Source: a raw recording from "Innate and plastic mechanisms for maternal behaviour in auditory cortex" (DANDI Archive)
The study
Isolated mouse pups emit ultrasonic distress calls, and virgin females can learn to retrieve them while co-housed with a mother and litter. The authors imaged calcium in excitatory or inhibitory auditory cortex neurons of female mice during tones, pup calls, and calls made faster or slower.

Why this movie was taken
It is one of many recordings collected to compare sound responses across animals with different pup experience; nobody chose this one, and it may be uneventful. It shows the left auditory cortex, in vivo, of a pup-experienced (co-housed) C57BL/6 virgin female. Two-photon imaging of a calcium indicator (type not recorded) in excitatory neurons; cells brighten as calcium rises with firing. Tempo-morphed pup calls (changed interval between syllables) were played, but sound times are not stored, so no brightening can be tied to a particular call. One grey panel, 232 frames at about 3.9 per second (0-59.14 s), cut from raw frames 645-878 of 1220. A running mean over 3 frames (0.8 s) and slight smoothing blur fast changes. Fixed contrast, gamma 0.7; no motion or bleaching correction, so drift or focus shifts may mimic brightness changes. Scale unknown; view may be rotated or mirrored.

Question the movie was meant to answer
Do excitatory neurons in an experienced female's auditory cortex respond to pup calls of altered tempo, and to which tempos?

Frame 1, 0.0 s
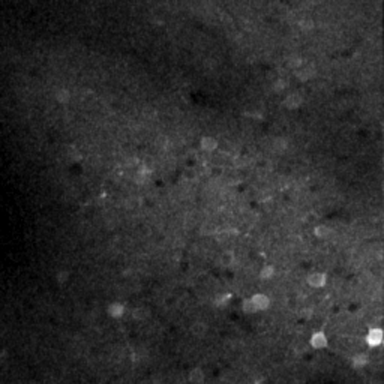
Excitatory neurons of the left auditory cortex carry a calcium indicator here. When one fires, calcium enters through voltage-gated channels and its soma brightens within a fraction of a second, then fades over about a second or more as pumps clear the ion. These cells receive thalamic and recurrent cortical input and are held in check by local inhibitory neurons; in other auditory cortex work, that balance makes sound responses sparse and tuned. The experiment asks whether pup calls with altered syllable intervals drive them, in a female whose co-housing may have reshaped that tuning.

At the start most of the population looks quiet: only a few somata rise above the diffuse glow of neuropil, the mesh of labelled dendrites and axons. Several are faint rings, as expected when indicator fills cytoplasm but is largely excluded from the nucleus. Two neighbouring neurons are much brighter, their angular somata giving off thin processes, probably dendrites. They could be firing, or could simply hold more indicator or resting calcium; one frame cannot tell. Paired round cells nearby have filled-looking centres, perhaps from nuclear indicator or an off-centre optical section. Small dark gaps are probably capillaries or unlabelled cells, and the broad dim band may be shadow from an overlying vessel.

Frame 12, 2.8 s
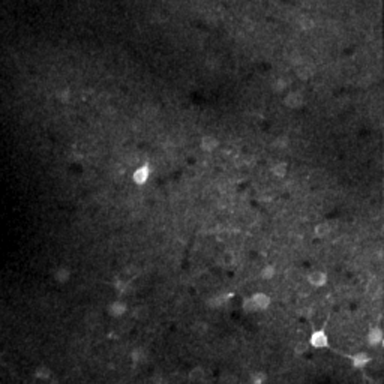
One neuron far from the bright pair has just fired strongly. Its soma was no more than a hazy patch until about 2.3 s, then about triples in brightness by 2.8 s, with a short stout process that is probably a dendrite. Such an abrupt rise suggests calcium entering during a burst of spikes. Cells around it and the neuropil barely brighten, so this is sparse activity rather than a population-wide response; whether a call drove it cannot be told.

Of the bright pair, the neuron at the field's edge fades steadily to little more than half its starting level, as expected if it had been firing and was clearing calcium, which favours activity over fixed high indicator. Its partner fires instead, nearly doubling in two steps near 1 s and 2.5 s. Dendrite-like processes light up with it, one reaching toward a third soma that brightens in the same two steps. Shared input could pair them, or the process may overlap that soma; the contact does not show a synapse. The tissue shifts by less than a tenth of a soma's width, so focus explains these stepped rises poorly.

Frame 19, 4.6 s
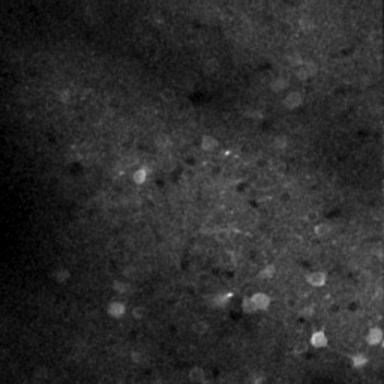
The neuron that fired near 2.8 s is now recovering. Its soma stays bright until about 3.3 s, then dims steadily to a modest glow by 4.6 s, a fast rise and slower fall that fits a spike burst followed by calcium extrusion and buffering. A thin process, perhaps a basal dendrite or the axon, shows briefly below it around the peak. The bright neuron with several processes near the field's edge also dims, and its processes fade with it, so both cells have probably slowed or stopped firing.

A small branched neuron elsewhere, just appearing at 2.8 s, peaks near 3.3 s and then fades gradually while the tissue stays nearly in place, so it probably fired too. In the neuropil a spot much smaller than a soma brightens from 3.1 s, stays strong until about 4.1 s and then weakens. A second spot, on a hazy soma beside the paired round cells, peaks at 3.8-4.1 s, just when a thin curved process not far from it lights up. These are probably calcium entry into stretches of dendrite or axon, and the matched timing suggests that this spot and process could belong to one neuron. A brief depth change could add to them. No population-wide brightening follows.

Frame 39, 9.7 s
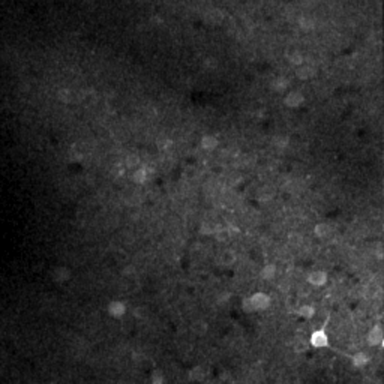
The neuron with dendrite-like processes near the field's edge, dim at 4.6 s, fires in at least two separate episodes. Its soma peaks near 5.4 s, fades steadily to its lowest level near 8.7 s, then climbs back to about its earlier peak by 9.7 s, as two spike bursts would produce. The perinuclear cytoplasm outshines the centre, as expected if the nucleus holds little indicator or its calcium lags. Two processes light up with the soma, consistent with spikes spreading into dendrites.

Two neighbours join the second episode. The third soma, toward which one process reaches, nearly doubles in brightness, having also risen slightly with the first episode. Another neuron, close to a probable capillary, brightens by about two thirds between 9.0 and 9.7 s with a short process. Shared input could explain this; the tissue is almost still, so a focus shift explains it poorly.

The neuron that fired near 2.8 s fades further, and the small neuropil spot disappears gradually. Activity remains sparse, and repeated firing alone does not show call tuning.

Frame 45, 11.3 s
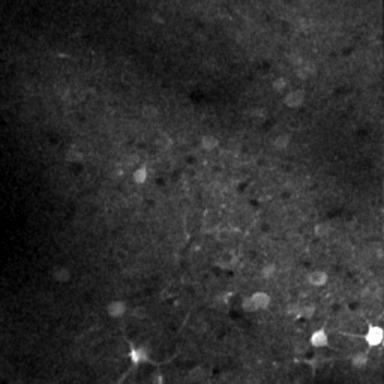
Activity now spreads across several neurons in succession instead of staying in one. The edge neuron, bright at the start and dim since, brightens at 10.0 s as a cytoplasmic ring beside the cell that fired at 9.7 s. By 10.5 s it is near the display limit, with a process pointing toward that first cell, probably a dendrite carrying spike-driven calcium. From 10.5 s a distant neuron, previously hidden in neuropil, also lights up with several branching processes. Shared input or a brief rise in network excitability could recruit them; the order does not show that one drives another, especially with 0.8 s averaging.

The first cell's centre fills in and its processes fade by 11.3 s, consistent with nuclear calcium lagging while dendrites clear faster. From 10.8 s a star-shaped neuron close to the first cell emerges with thin processes, in step with the distant neuron, and the neuron that fired at 2.8 s brightens again weakly. Focus may contribute to the faintest outlines, but the tissue moves little and other quiet somata hold steady, so it poorly explains these rises. Most cells remain quiet.

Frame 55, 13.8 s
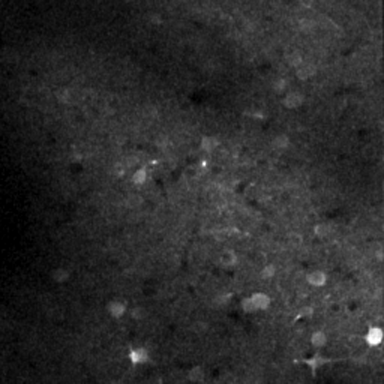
Some of the neurons recruited near 11 s fire a second time while the first cell recovers. The distant neuron loses its branches by 12.5 s and its soma falls to half its peak by 12.8 s, then brightens again from 13.1 s and is holding by 13.8 s. The star-shaped neuron close to the first cell also dims and returns, now brighter than before, with beaded processes, and a small spot near it follows the same two peaks. Such matched rises in separated cells suggest shared input, possibly sound; the tissue is nearly still, so a focus shift explains them poorly.

The neuron that fired at 9.7 s dims steadily to a faint round soma by 13.8 s, so it has probably stopped firing while pumps clear calcium. The edge neuron stays near the display limit; it may still be spiking, or carry a calcium load large enough to hide early decay. Its dendrite fades out by about 12.8 s, well before its soma. Thin processes have more membrane per volume and probably clear calcium faster; in visual cortex, too, dendritic signals decay faster than somatic ones (PMC6974354).

A quiet ring-shaped soma appears by 13.1 s, perhaps a focus change. Two small neuropil spots brighten from 13.3 s, one strongly by 13.8 s, possibly local calcium entry in dendrites or axons, without a matching soma response.

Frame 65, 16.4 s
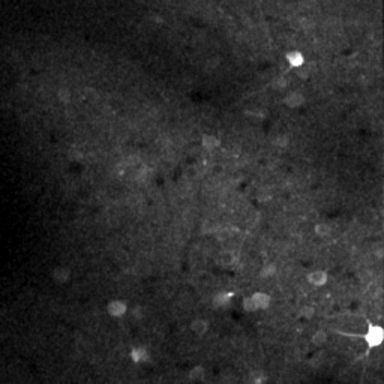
A second cluster of activity begins about five seconds after the first, again in a few separated neurons. A soma that was barely visible at 15.1 s, far from the edge neuron, brightens from 15.6 s and is intense by 16.4 s, with a long thin process, a dendrite or axon, showing from 15.9 s. The edge neuron, still bright from its earlier burst, fires again: its dendrites reappear at 15.9 s and several stand out by 16.4 s, probably as spikes carry calcium into them. Its soma is at the display limit, so burst sizes cannot be compared. Overlapping onsets could reflect shared input, including sound, but chance remains possible.

The small spot on the hazy soma beside the paired round cells brightens from about 14.8 s and peaks near 16.1 s, and the thin curved process lights up with it at 15.6-16.1 s, as both did near 3.8 s. They are probably branches of one neuron whose soma lies outside this plane. The two neuropil spots of 13.8 s fade. The star-shaped neuron dims away and the distant neuron's soma dims too, gradually rather than abruptly, which fits calcium clearance after their second burst.

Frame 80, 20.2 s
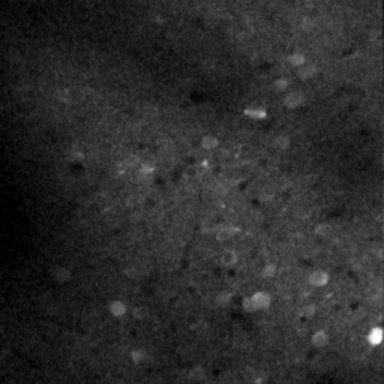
The second cluster of firing is ending, and the new calcium signals are smaller and more local. The neuron that fired at 16.4 s loses its thin process by 16.9 s, while its soma dims steadily to a modest glow by 20.2 s. The edge neuron's dendrites last slightly longer and disappear by 17.7 s, but its soma stays near the display limit. This repeats the earlier pattern of thin branches clearing calcium faster than cell bodies.

A small neuropil spot beside a quiet soma, the same one that lit up strongly at 13.8 s, brightens sharply by 18.9 s, persists at 19.5 s and fades by 20.2 s; that soma hardly changes. A short process segment, already faintly visible, then lights up abruptly at 20.2 s. Both are probably calcium entering dendrites or axons, perhaps of neurons whose somata lie outside this plane.

The first cell near the edge fires weakly: between 18.9 and 19.7 s its soma doubles in brightness as a cytoplasmic ring with a dark nucleus, then fades. The tissue hardly moves meanwhile, so a focus shift explains this poorly.

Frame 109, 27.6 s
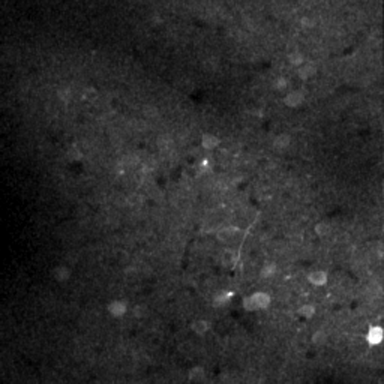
Several neurons fire in turn before the edge neuron recovers and bursts again. The dimmer of the paired round cells brightens by more than half at 20.7-21.0 s, with a thin process, so it is not a silent cell, and the neuron that fired at 2.8 s brightens again near 22.3 s. The edge neuron's soma falls gradually to about half the display limit by 26.1 s, then returns to it by 27.1 s, with a long thin process lit from 26.6 s as a new burst carries calcium into its branches. Its long bright spell was therefore slow calcium clearance, perhaps with continued spiking, rather than fixed high indicator.

The small spot on the hazy soma flares at 21.2 s, fades by 24.1 s and flares again at 27.6 s. The thin curved process brightens with it both times, faintly at first, which strengthens the idea that they are one neuron. The later flare follows the edge neuron's burst, as shared input might produce, but the earlier one comes without it.

The process segment lit at 20.2 s fades by 24.1 s, while the neuropil spot beside a quiet soma strengthens from 24.1 s and peaks near 24.7 s, when a fine branching arbor nearby shows briefly. Most somata stay quiet.

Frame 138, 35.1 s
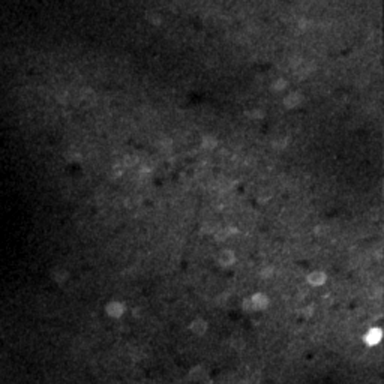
The edge neuron completes another cycle of calcium clearance and renewed firing. Its dendrites fade by 28.9 s and its soma falls to about half the display limit by 31.2 s. From 31.7 s it brightens abruptly, with a thin process, and peaks near 32.3 s; after a slight dip it rises again at 33.0-33.3 s with more dendrites, probably a second burst only about a second after the first. By 35.1 s the branches have faded while the soma stays bright. The decay after 27 s was quicker than that after 16 s, so the earlier plateau probably included continued spiking. Bursts beginning near 10, 15.7, 26.5 and 31.7 s are spaced by about one or two times 5-6 s, which could reflect repeated sound, but the close pair does not fit, and so few events cannot exclude intrinsic rhythm or chance.

The neuron close to a probable capillary, active near 9.7 s, fires between these bursts, weakly near 28.2 s and more strongly at 30.2-30.5 s with an adjacent looped process; the process is gone by 31.2 s and the soma is near baseline by 32.5 s.

The spot on the hazy soma and the curved process fade and hardly respond to the edge neuron's latest bursts, weakening the shared-input idea. A ring soma that stays clearer from 30.2 s may reflect focus.

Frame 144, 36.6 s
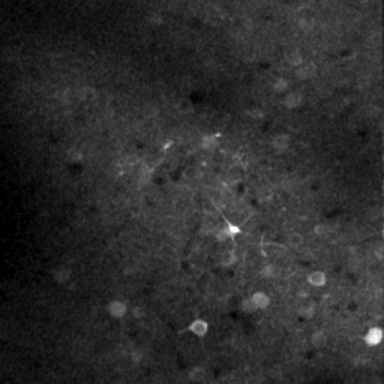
A new group of cells and processes becomes active while the edge neuron recovers. A process segment and a separate small spot beside a quiet soma light up first, at 35.8 s. By 36.1 s a compact body near the field's centre is intense, and by 36.6 s several thin branches radiate from it. It is smaller than neighbouring somata, so it may be the edge of a soma or a dendritic branch point just within the plane. Its branches, and a separate branching process nearby, probably carry spike-driven calcium. A soma that had shown only faintly also becomes a bright cytoplasmic ring with a short process, doubling in brightness from 35.8 s.

Near-simultaneous onsets fit shared input, possibly sound, or a brief rise in excitability. The edge neuron dims without new dendritic signals, so this differs from its bursts. The tissue hardly moves, and quiet cells keep their places, so the group is unlikely to have been carried into view. A small depth change could still sharpen a few faint outlines, and arousal, which this recording does not measure, could alter firing.

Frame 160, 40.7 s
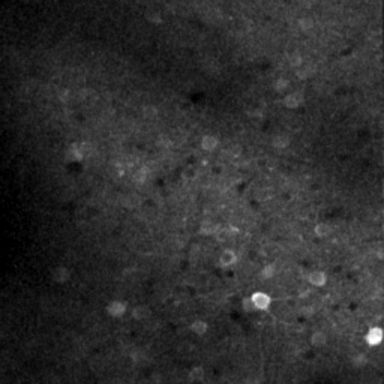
Firing passes to other neurons in turn as the central group recovers. The compact central body loses its branches by 38.7 s and leaves only a weak streak. The soma that became a ring at 36.6 s fades until 38.1 s, then brightens again by 38.9 s, probably a second burst. From 37.4 s the round cell near the edge neuron brightens with a process, and so does its star-shaped partner, the soma toward which it reached in the opening seconds; both decline after about 38.9 s.

The edge neuron dims until about 38.4 s, then returns to the display limit with a dendrite at 39.4 s, about 6 s after the second of its last two bursts but about 7 s after the first. That leaves the 5-6 s spacing suggestive only. A far-off neuron beside another dark vessel profile lights up at nearly the same time, with several processes by 39.7 s, while the neuron at the first capillary stays quiet.

At 40.7 s one of the paired round cells fires, its cytoplasm outshining its centre and several thin processes appearing. Its filled look at rest therefore did not mean it was unresponsive; cytoplasmic calcium probably rises before nuclear calcium. Its partner stays dim, which argues against a focus shift.

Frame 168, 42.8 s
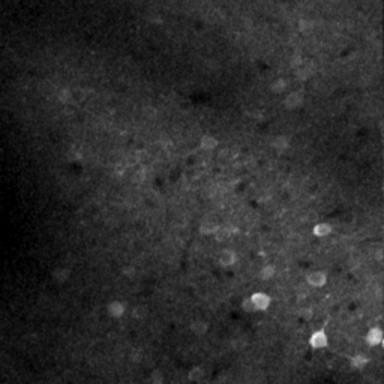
Firing passes to a new set of cells as the paired round cell recovers. That cell peaks at about 41.2 s and its branches fade by 42.0 s. Its centre, about a fifth dimmer than its cytoplasm near the peak, matches it again by 42.2 s as the cytoplasm dims, which supports the idea that nuclear calcium lags the cytoplasm.

The round cell near the edge neuron brightens from 41.0 s and keeps climbing to 42.8 s, fastest at the beginning and end, to more than three times its starting level. Such a long climb fits continued or repeated spiking rather than a single brief burst. Its star-shaped partner begins to rise at about 42.0 s with a process pointing toward it, and at 42.5-42.8 s a more distant ring soma lights up. The round and star-shaped cells also brightened together near 37.4 s, so they may share input, possibly sound, although the round cell starts up to a second earlier this time.

The edge neuron clears calcium and drops below the display limit without joining. Fainter outlines shift slightly, but focus alone poorly explains the large, staggered rises.

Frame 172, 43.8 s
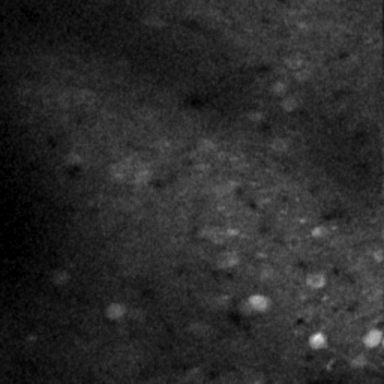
The last firing episode is probably ending, but the imaged tissue also moves, so calcium clearance cannot be cleanly separated from a change in depth. The round cell near the edge neuron stays intense to about 43.0–43.3 s, then dims while its upper process fades, disappearing by 43.8 s. The process toward the star-shaped neighbour goes too, and that neighbour softens. The distant ring soma loses its ring and most of its brightness from 43.3 s. All this fits spiking having stopped.

Yet quiet somata and capillary-like gaps change outline over the same second, the dim partner of the paired cells merges with its neighbour, and a short curved process appears below the round cell from 43.3 s. Such simultaneous changes point to brain motion, perhaps from the animal moving. The branch loss is therefore weak evidence for fast dendritic clearance, and the new process need not mean firing. The edge neuron shows no clear new burst.

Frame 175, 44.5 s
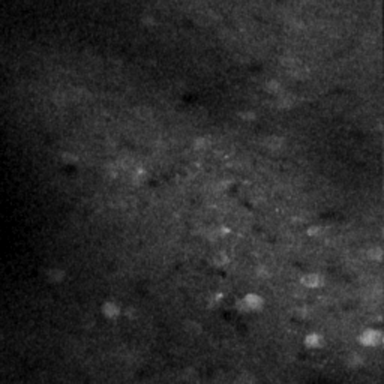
The brain is still moving, and this now dominates the signal more than new firing does. From 43.8 to 44.5 s somata and capillary-like gaps slide together in one direction by about a third of a soma's width, nearly equally across the field, as expected when the whole cortex shifts beneath the microscope. The ring soma stretches sideways and other cell edges soften, largely because averaging overlaps successive positions.

The round cell near the edge neuron keeps dimming, and the edge neuron weakens slightly without new dendrites. Both fit calcium clearance after spiking, but movement probably contributes. The curved process below the round cell is gone by 44.3 s, supporting the view that it was only briefly carried into focus.

The spot on the hazy soma beside the paired round cells returns at 44.3-44.5 s, and another small spot sharpens in a distant hazy cluster. Local calcium entry is possible, since the first spot flared before, but a depth change could expose both.

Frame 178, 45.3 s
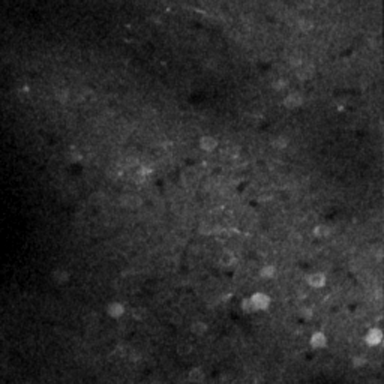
The tissue springs back after the movement, and no soma clearly starts firing. Between 44.5 and 45.1 s the cells return almost to where they were before the slide, then nearly stop. As they do, the ring soma regains its dark nuclear centre, the paired round cells separate again and capillary-like gaps sharpen. Their earlier merging and filling therefore came largely from motion blur, not from calcium entering nuclei.

The pattern of quiet cells again matches that before the movement, so depth has probably been restored as well. Yet several small spots and a thin process emerge together in distant parts of the field as the movement ends. They lie too far apart to belong obviously to one neuron. A brief depth change could expose them, but movement may also have come with real activity: in other work, some auditory cortex neurons change their firing around small spontaneous body twitches (PMC13326863). The spot on the hazy soma becomes a weak streak, and one near the field's centre gives way to a thin branching process, so movement probably explains those two.

The edge neuron looks rounder but shows no dendrites or clear burst, although its 5-6 s spacing would place one about now. That weakly counts against a regular rhythm.

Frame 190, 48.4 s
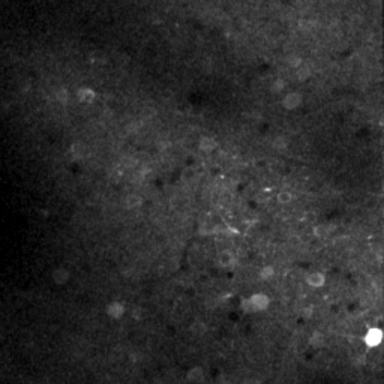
The edge neuron fires strongly again, about 8 s after its last clear burst, which further weakens the idea of a regular 5-6 s rhythm. At 47.4 s its cytoplasm outshines its centre and a thin process appears. By 47.9 s its soma is at the display limit with several dendrites lit, as expected when spikes carry calcium into the branches and the nucleus lags.

Before that, the distant spots and thin process that emerged as the movement ended peak near 45.8 s and fade by about 47 s. They do not return when the tissue, after a small further drift, settles back by 48 s, which favours brief calcium signals over a depth change. Three spots around a faint soma also brighten together from 45.8 s, peak near 46.3 s and fade together by 47.9 s, while the soma barely changes. They are probably cross-sections or boutons of one active neuron whose soma lies outside this plane.

The round cell beside the edge neuron fades steadily, which fits continued calcium clearance. By 48.4 s a central branch has brightened, and a small spot, a nearby ring soma and a distant ring soma have emerged. Shared input, possibly sound, could recruit them; a depth change may reveal some, but most other somata hold steady.

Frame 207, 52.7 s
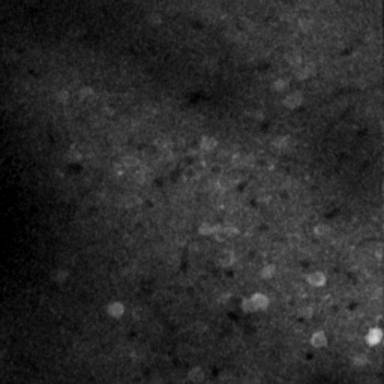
The wave of activity around 48 s subsides, and the edge neuron clears calcium without a clear new burst. Its dendrites are largely gone by 49.2 s, but its soma drops below the display limit only around 50.7 s and is still dimming at 52.7 s, again with branches recovering before the cell body.

The distant ring soma peaks near 49 s, when two small spots near it light up. They fade over the next second or so, faster than the soma, so the spots may be its own processes, although no connection is visible. A second, fainter ring soma also brightens briefly at 49.2 s, and the spot on the hazy soma flares with the thin curved process at 48.9-49.2 s, again together. The central branch weakens, and the small spot, joined near 48.6 s by another in the neuropil, fades by about 50.4 s. The ring soma beside it vanishes by 49.2 s, faster than other somata recover, so a focus shift may have contributed to its appearance.

The round cell near the edge neuron re-emerges modestly from 51.2 s as an angular cytoplasmic ring, and its star-shaped partner brightens with it. Weak firing is likely, given their earlier pairing, but another ring's centre fills in, so depth may also have changed.

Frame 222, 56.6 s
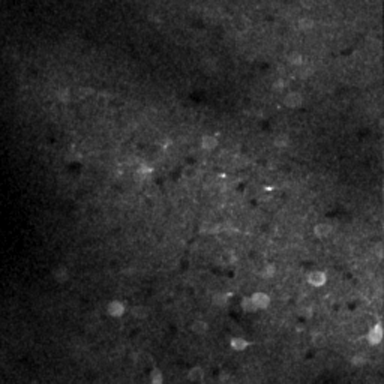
A third cluster of activity recruits separated neurons over about two seconds, after a quiet spell to 54.0 s. A compact body in the hazy distant cluster flares by 54.8 s, and a branch beside it shows at 55.8 s as the body weakens. The round cell's star-shaped partner lights up at 55.3 s with radiating processes, probably dendrites, then fades by 56.6 s; the round cell stays dim this time, so their link is not obligatory. The thin curved process near the field's centre and the spot on the hazy soma peak together near 55.8 s, as they have before.

By 56.6 s the edge neuron has several lit dendrites, about 9 s after its last burst, again irregular, but its soma brightens little, so the burst is probably small. A previously hidden soma with a short process also appears, and so do two intense spots, the same pair that lit up near 48.6 s, probably dendrites or axons of other cells. A ring soma that had been steady brightens by about a fifth.

Shared input, possibly sound, could explain the clustering. The tissue slides by about a seventh of a soma's width and returns at 54.3-55.0 s, overlapping the first flare; that flare then decays slowly in still tissue, so it was probably a real calcium signal. Arousal linked to movement could also have raised firing.

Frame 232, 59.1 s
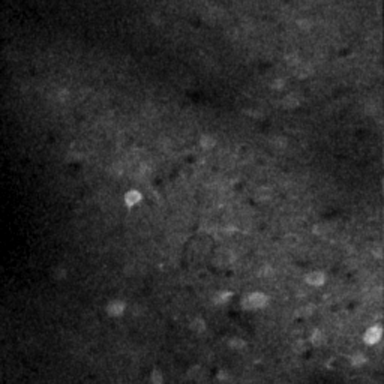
The edge neuron fires a second burst only about 1.5 s after the one at 56.6 s, which, like the close pair near 32-33 s, argues against a regular rhythm. Its dendrites fade by 57.1-57.3 s, return at 57.9 s and are mostly gone by 58.4 s, when its soma reaches a peak well short of its earlier ones. The thin curved process near the field's centre and the spot on the hazy soma brighten together again at 57.9 s, along with several small spots, so shared input, possibly sound, remains plausible. The soma with a short process and the two intense neuropil spots meanwhile fade.

From 58.9 s a distant neuron, not visible at 58.6 s, lights up, and by 59.1 s it is a bright cytoplasmic ring with a short process. It is the ring soma that brightened faintly near 49.2 s, so a strong spike burst is the likelier reading. The tissue moves slightly at the same time: the paired cells merge and other somata blur sideways, so a depth change may still have helped expose it. Activity stays sparse to the end, and without sound times no tempo preference can be assigned.

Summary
Excitatory neurons in auditory cortex integrate thalamic and recurrent input under local inhibition. Spike bursts admit calcium, which brightens the soma and often its dendrites; pumps and buffers then restore the resting level. Here firing was sparse, and most somata stayed dim. The round cell near the field's edge fired near 1, 2.8, 5.4, 10, 38 and 43 s, weakly at other times, and usually with its star-shaped partner. Its neighbour, the edge neuron, began bursts near 10, 15.7, 26.5, 31.7, 33, 39 and 47.5 s, with smaller ones near 56.5 and 58 s, sometimes staying bright for many seconds. Other cells joined in loose clusters, at about 10-11, 13-14, 16, 36, 46-49 and 55-58 s, with changing membership. Both paired round cells fired, one at 21 s and the other at 40.7 s. Small neuropil spots and thin processes also flared without matching somata. The brain slid and sprang back at 43.3-45.1 s, and moved less near 47, 54.5 and 59 s, so changes at those times may partly reflect motion or depth. Elsewhere the tissue was nearly still, so most rises are probably calcium signals.

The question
This movie does not answer it. It shows that excitatory neurons in this experienced female were active during a recording with tempo-altered calls, for example at 9.7-11.3, 15.6-16.4, 36.1-36.6, 47.4-49.2 and 54.8-57.9 s. Separated cells brightening within a second or two could share sound input, but spontaneous activity, arousal or movement could do the same. The edge neuron's early 5-6 s spacing hinted at a repeated stimulus, yet the close bursts near 32-33 and 56.5-58 s and later intervals of about 8-9 s argue against a fixed rhythm. Without sound times, no response, preferred tempo or effect of experience can be assigned; a comparison with inexperienced females would also be needed.

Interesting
1. The edge neuron produced the most strong bursts of any soma here, but this is probably not a fixed trait. In about a minute of each of two other recordings of the same field, one with normal calls, it burst only three or four times, and the round cell was the busier one. Changing input or brain state is a better guess than unusual excitability or expression. Confidence is high for the difference, low for the cause. Recordings with known sound times and tracked arousal could separate these.

2. Thin branches usually dimmed before somata (12-13.8, 16.9-17.7, 49.2-50.7 s), and one paired round cell's centre lagged its cytoplasm by about a second (41-42.2 s). Faster dendritic clearance, also reported in visual cortex (PMC6974354), and delayed nuclear calcium could explain this. Confidence is moderate, because saturation and motion interfere. Fast, motion-corrected volumetric imaging with a nuclear marker would test it.

3. Some separated spots and processes behaved as units. The spot on the hazy soma and the thin curved process flared together near 3.9, 11.8, 16, 21, 27.5, 49, 55.8 and 58 s, and three spots around a quiet soma rose and fell together (45.8-47.9 s). Both groups kept their coupling in the other two recordings, so each is probably one neuron whose soma lies outside the plane. Confidence is fairly high for the coupling, moderate for a single-cell source, since shared input could mimic it. Sparse labelling and volumetric tracing could decide.

